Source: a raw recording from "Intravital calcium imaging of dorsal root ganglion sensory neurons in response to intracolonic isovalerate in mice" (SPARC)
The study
The authors image the exposed L6 dorsal root ganglion of live, isoflurane-anaesthetised NaV1.8-GCaMP6s mice by confocal microscopy while isovalerate (200 µM) is given into the colon through a rectal catheter. They ask whether it activates sensory neurons and whether serotonin signalling is involved. A separate group receives alosetron, a 5-HT3 receptor antagonist, 10 min before isovalerate.

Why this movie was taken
It is one of many recordings, made in males and females, to compare neuronal activity at baseline and after isovalerate, with or without alosetron. This mouse is in the alosetron plus isovalerate group and has several files. Which protocol step this file covers, and whether or when an enema is given in it, is not recorded. Grey is GCaMP6s in NaV1.8 neurons (brighter when calcium rises). Single panel, 172 frames, about 1 s apart, 0 to about 174 s; 1.66 µm per pixel (field about 850 µm wide). Lightly smoothed, gamma 0.7, one contrast for the whole movie, so brightness cannot be compared between movies. Movement is not corrected; whether frames are single planes is not stated.

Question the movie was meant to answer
Does GCaMP6s signal in the ganglion's neurons change during the recording, and if so in which cells and when?

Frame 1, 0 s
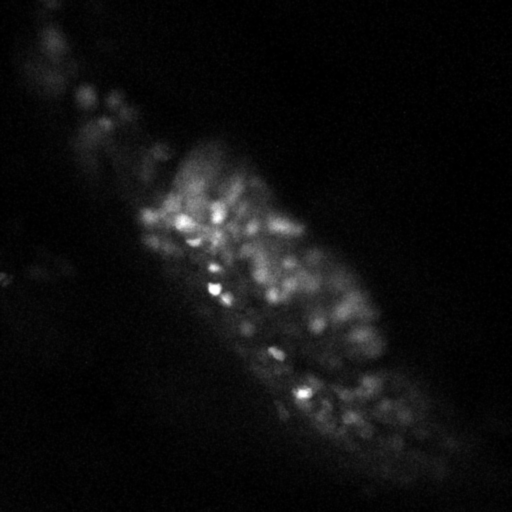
The L6 dorsal root ganglion holds the cell bodies of sensory neurons, and GCaMP6s marks those of the NaV1.8 lineage, mostly nociceptors. Each neuron sends one axon branch to the periphery and another to the spinal cord. Spikes from the periphery can invade the soma and open voltage-gated calcium channels, so the reporter brightens within about a second and fades over several. Only a small minority of L6 neurons supply the colon; the rest serve skin, muscle and other pelvic organs. In other work, isovalerate, a microbial metabolite, makes enterochromaffin cells release serotonin, which excites afferent endings through 5-HT3 receptors. Alosetron should block that step, but whether either drug is acting during this file is unknown.

The ganglion is now mostly dim, with many somata packed along its length and blurred where they lie deeper or out of focus. A few cells along one flank are far brighter, roughly 20 µm across, as expected for small-diameter neurons. They may be firing, but strong expression, shallow position or calcium loading from surgical injury would look the same. One frame cannot separate these; a rise and decay in a cell that stays in place and in focus would indicate activity.

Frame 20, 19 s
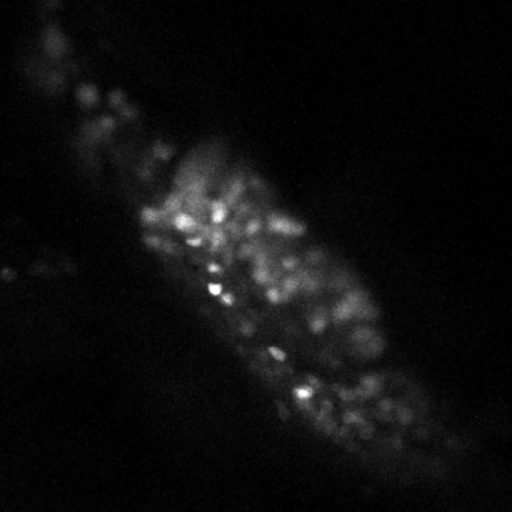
One neuron on the lower edge of the ganglion, near its tapered tip, probably fired a short burst. Its soma is indistinct at 0–1 s, rises within about 2 s to roughly five times its starting signal at 3 s, then fades with a time constant near 5 s: mostly gone by 10 s, flat by about 17 s. The fast rise and smooth slower fall fit spikes entering the soma, followed by calcium clearance and GCaMP6s decay. Nearby cells did not brighten with it, so a focus shift is a less likely cause. Its target organ is unknown, and one isolated event could be spontaneous firing.

A neuron on the flank opposite the bright cells did the reverse: it dimmed steadily from the first frame and had lost about a third of its signal by 17–19 s. It may be clearing calcium raised before the recording, but slow defocus would look much the same.

The brightest flank cells stayed bright, with no separate rises and decays. That favours high expression, shallow position or lasting calcium load over brief bursts, though steady firing remains possible. There is no ganglion-wide response so far.

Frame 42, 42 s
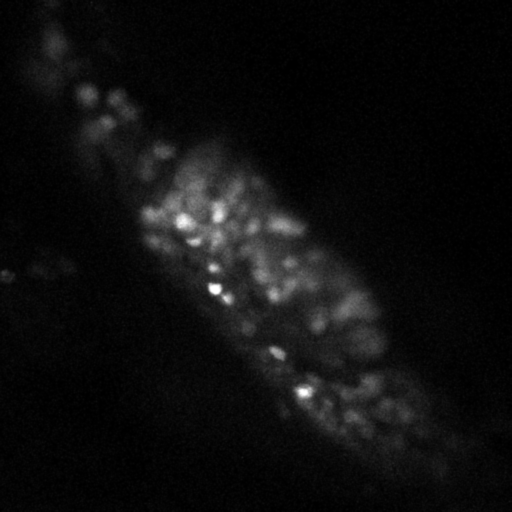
One neuron inside the tapered end of the ganglion probably produced a small calcium transient in an otherwise quiet population. Its soma brightens by about a quarter at 29–30 s and is back near its starting level by about 33 s, while the surrounding somata stay flat. Such a small rise with a decay of a few seconds fits one or a few spikes. It lies some 65 µm from the lower-edge neuron that fired earlier, which stays silent here, so a second cell is active. Few DRG neurons fire without a stimulus under anaesthesia, about 4% in mice given ketamine and xylazine (PMC6625980), so this sparse activity is what a resting population should look like.

The bright flank neurons held nearly constant from 19 to 42 s, which fits high expression or a lasting calcium load, though regular firing would also give a plateau. A few somata toward the upper end became slowly clearer while the dimming neuron on the opposite flank kept fading. A slow shift in depth could do both. Nothing here indicates a stimulus reaching the neurons, and the quiet cannot be credited to alosetron.

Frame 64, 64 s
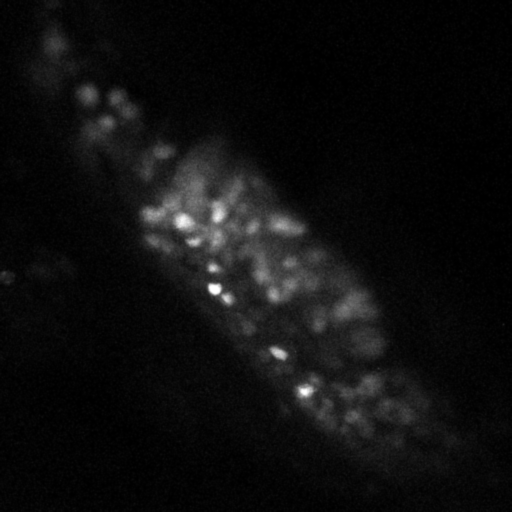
Two different neurons in the tapered lower end probably fired within about 2 s of each other. The stronger is the cell inside the tapered end that gave the small transient at about 30 s: it brightens from 51 s, peaks at 53 s at nearly three times its resting signal as a bright ring around a darker centre, and is back near its starting level by about 61 s. The ring fits calcium-bound GCaMP6s in the cytoplasm, since the sensor is largely excluded from the nucleus. The lower-edge neuron that fired at 3 s joins at 53 s, holds a weaker signal until about 57 s and fades by 62 s. The near coincidence could mean a shared peripheral input, but one pairing may be chance.

One bright flank neuron, the elongated one, did not keep its plateau: it brightened by about 60% between 44 and 56 s and stayed there. It was displaced sideways by about 4 µm at the same time, so movement into focus is the likelier cause, although sustained calcium entry is not excluded. Both firing neurons fell back while that shift persisted, which argues that their signals were calcium. The uppermost and lowest flank neurons stayed steady. Sparse firing of two cells says nothing yet about isovalerate or alosetron.

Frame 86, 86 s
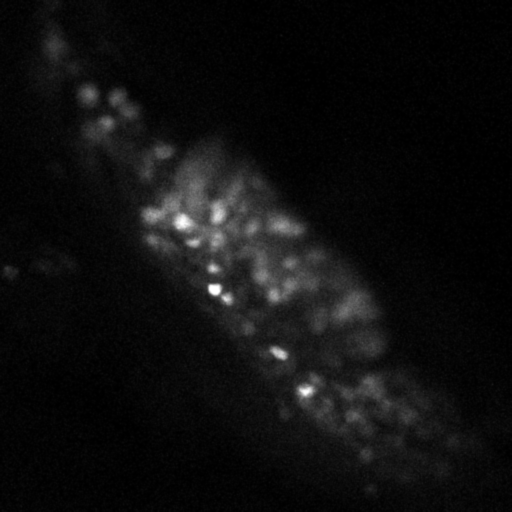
The lower-edge neuron probably entered a longer episode of firing. Its soma is at its resting level at 74 s, reaches about three times that level by 77 s and holds there, with small fluctuations, to 86 s. This is the cell that brightened at 3 and 53 s, each time fading within seconds, so the sustained signal fits repeated bursts or ongoing low-rate firing that keeps calcium from clearing.

The tissue also shifted, which makes this less certain. A dim soma inside the tapered end and a cell outside the ganglion came into view at about 67–72 s, a faint soma at the very tip emerged gradually between 73 and 80 s, and a soma in the middle of the ganglion softened. Those changes look like a tilt or depth change bringing other cells into focus. The lower-edge neuron rose several seconds after the main shift, from a level that had not moved, so calcium is the better reading for it.

The other neurons stayed quiet. The bright flank cells kept their levels, the elongated one remaining at its new, brighter level. There is still no population response, and the quiet cannot be assigned to alosetron or to the absence of a stimulus.

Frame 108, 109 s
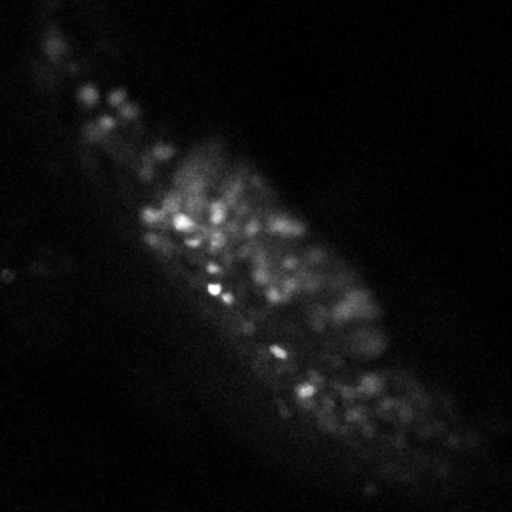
The lower-edge neuron continued its long episode and then stopped. Its signal fluctuates between 86 and 98 s, peaks at about 95 s at four times its resting level, then decays smoothly to rest by about 106 s, while the faint soma at the tip nearby remains. The final fall has a time constant near 5 s, like the decay after this cell's burst at 3 s. This fits a neuron that fired repeatedly for some 25 s from about 75 s, then cleared its calcium when firing stopped.

Tilt remains a partial alternative, because a dim soma inside the tapered end and a cell outside the ganglion also faded between about 97 and 105 s, as though the earlier depth change reversed. The lowest bright flank neuron lost its sharp edge for a time as well, and the faint profile beside it had become clearer. The fluctuations, and the matching decay, still favour calcium for the lower-edge cell.

Most other neurons stayed at rest, with no coordinated response, and the upper bright flank neurons kept their plateau. One neuron firing for longer does not indicate colonic input, or tell whether alosetron is acting.

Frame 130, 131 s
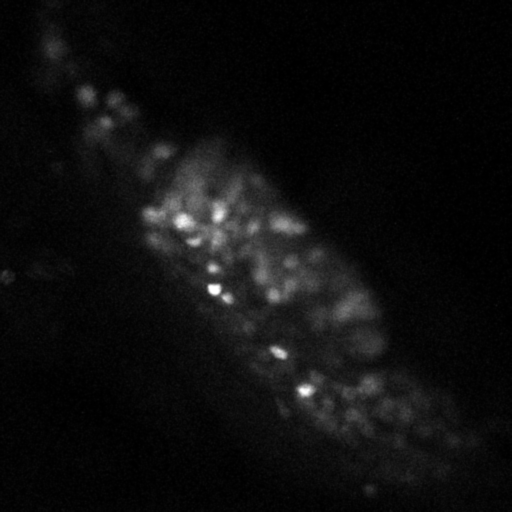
The ganglion's neurons stayed mostly at rest from 109 to 131 s. The lower-edge neuron is silent and so is the cell inside the tapered end, so the two responders account for five probable events in 131 s: at about 3, 30, 51–53 (one in each cell) and 75–100 s. Such intermittent firing in two cells is not an afferent volley.

One more neuron is a possible responder. The faint soma beside the lowest bright flank neuron brightens by about 40% from 120 to 123 s and is back by about 129 s, the time course of a small transient. But the tissue moved just then: the elongated flank neuron dimmed from about 122 s and recovered by about 130 s, the lowest flank neuron regained its compact outline by about 124 s, and two neighbouring somata at the upper end softened and dimmed from about 124 s. A tilt could explain all of these, so I would not count it.

The faint soma at the tip persists while the lower-edge one beside it stays invisible, which fits a calcium signal that ended. The uppermost flank neuron held its plateau, and nothing reveals stimulus or alosetron action.

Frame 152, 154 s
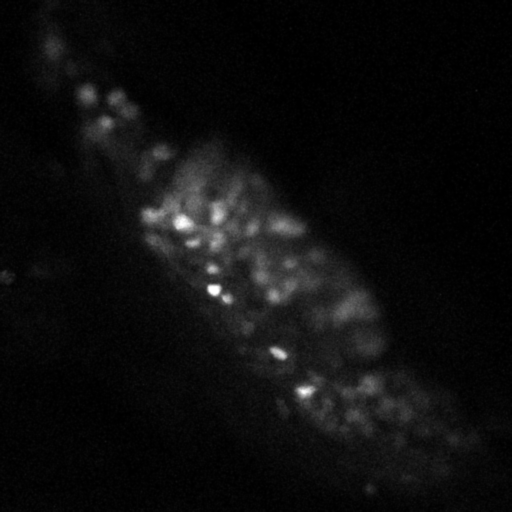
One neuron on the bright flank, about midway along the ganglion, probably produced a small calcium transient. This dim soma, lying between the upper bright cells and the elongated one, brightens by about 35–40% at 144 s and returns to its starting level by about 150 s. The rise within about a second and slower fall fit one or a few spikes, and the tissue around it neither brightened nor moved at that moment. It is the first probable responder away from the tapered end, so the sparse firing is not confined there. The rest of the ganglion stayed at rest, including the two earlier responders, though single spikes or activity in deeper cells could be missed.

The two neighbouring somata at the upper end that softened earlier became clearer again from about 142 s. Over the same interval, an elongated profile in mid-ganglion and the bright somata on the opposite flank softened slightly. Such opposite, slow changes in separate places support a small tilt of the ganglion, not calcium entry in one group and clearance in another.

The uppermost bright flank neuron still holds its plateau, now for over 150 s, most simply explained by high expression or a lasting calcium load. The quiet elsewhere still cannot separate baseline, absence of stimulus and alosetron block.

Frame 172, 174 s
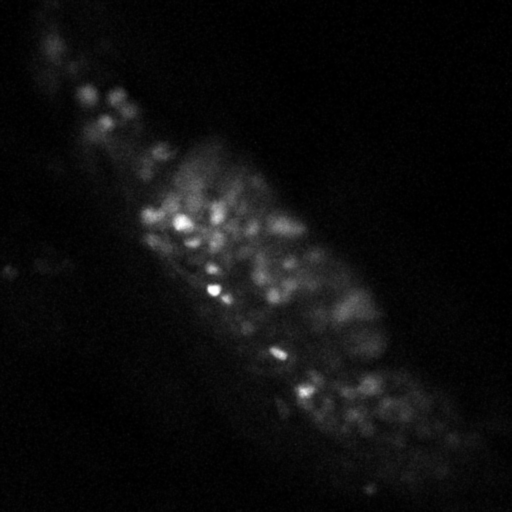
The lower-edge neuron near the tip probably fired again. Its soma is at rest to 160 s, rises within about 2 s to some five times that level at 162 s and has faded almost completely by 170 s, while the soma at the tip beside it holds steady. A rise this fast and a fall over several seconds fit a short burst followed by calcium clearance. This is the cell seen at about 3, 53 and 75–100 s, so it has now had four episodes and is firing intermittently. Its steady neighbour makes a local depth shift unlikely.

The other neurons stayed at rest. The uppermost flank cell kept its plateau to the end, and the lowest one softened slightly, as with earlier tilts. Over 174 s, the movie shows isolated, probable events in three neurons, two at the tapered end and one midway along the bright flank, and no population response. Whether that reflects baseline, no enema or alosetron block cannot be told from this file.

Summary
The L6 ganglion holds the cell bodies of sensory neurons. Spikes arriving from the periphery can invade the soma and open calcium channels, so GCaMP6s brightens and then fades as calcium is cleared. Over 174 s nearly all the visible NaV1.8-lineage neurons showed no clear transient. Three probably fired. A lower-edge neuron near the tapered tip had four episodes: short ones peaking at about 3, 53 and 162 s and a long one from about 75 to 100 s. A second neuron, inside the tapered end about 65 µm away, gave a small transient at about 30 s and a strong one at 51–61 s, starting within 2 s of its neighbour's. A third, midway along the bright flank, gave a small one at 144 s. A faint soma at the tip emerged from about 75 s and stayed, more likely through a depth change. Of the brightest flank neurons, the uppermost held a plateau, fitting high expression or lasting calcium load, although steady firing is not excluded. The elongated one brightened by about 60% between 44 and 56 s and stayed up while shifting sideways, so movement into focus is likelier than calcium. Slow softening and sharpening elsewhere mostly fit tilt of the living tissue. No coordinated response appeared.

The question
Partly answered. GCaMP6s signal probably changed in three neurons: the lower-edge cell at about 3, 53, 75–100 and 162 s, the cell inside the tapered end at about 30 and 53 s, and the mid-flank cell at 144 s. Among the frames shown again, the lower-edge soma is visible at 86 s but not at 0, 42, 131 or 174 s; the brief events fall between them. The fast rises and decays of several seconds, with steady neighbours, favour calcium over movement for the short events; the long episode is less secure because other cells came into and out of focus near its start and end. The other neurons show no clear transient, but deep cells are blurred and the brightest flank cell reaches the top of the display range, so small responses could be missed. With no recorded enema time or protocol step, the movie cannot show whether isovalerate activated neurons or alosetron prevented it.

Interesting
1. The lower-edge neuron fires intermittently, with one long episode (about 25 s) and three brief ones. What appears to be the same cell also fires in two other recordings of this mouse, twice in Image3 and three times in Image4, so this is probably ongoing activity in a single afferent that is not tied to one protocol step. Confidence is moderate, because the cell is dim and its identity across files rests on position. Lidocaine on the nerve would test whether the firing arises in the periphery, as it silenced spontaneous transients in inflamed mice (PMC11017743).

2. Two neurons opposite the bright cells, toward the lower end, were clear at 0 s. One lost half its signal by 42 s; the other fell more slowly, losing more than half by 86 s, and neither recovered by 174 s. They may have been clearing calcium raised before recording, for instance by handling or an earlier stimulus. Confidence is low, since defocus or bleaching would look similar. A red reference and a longer baseline would separate these.

3. The uppermost bright flank neuron's lasting plateau may mark an injured or calcium-loaded cell. Confidence is low; high expression is equally plausible. Calcium-lifetime imaging, nerve block with lidocaine and later ATF3 staining could distinguish calcium load, steady firing and injury.

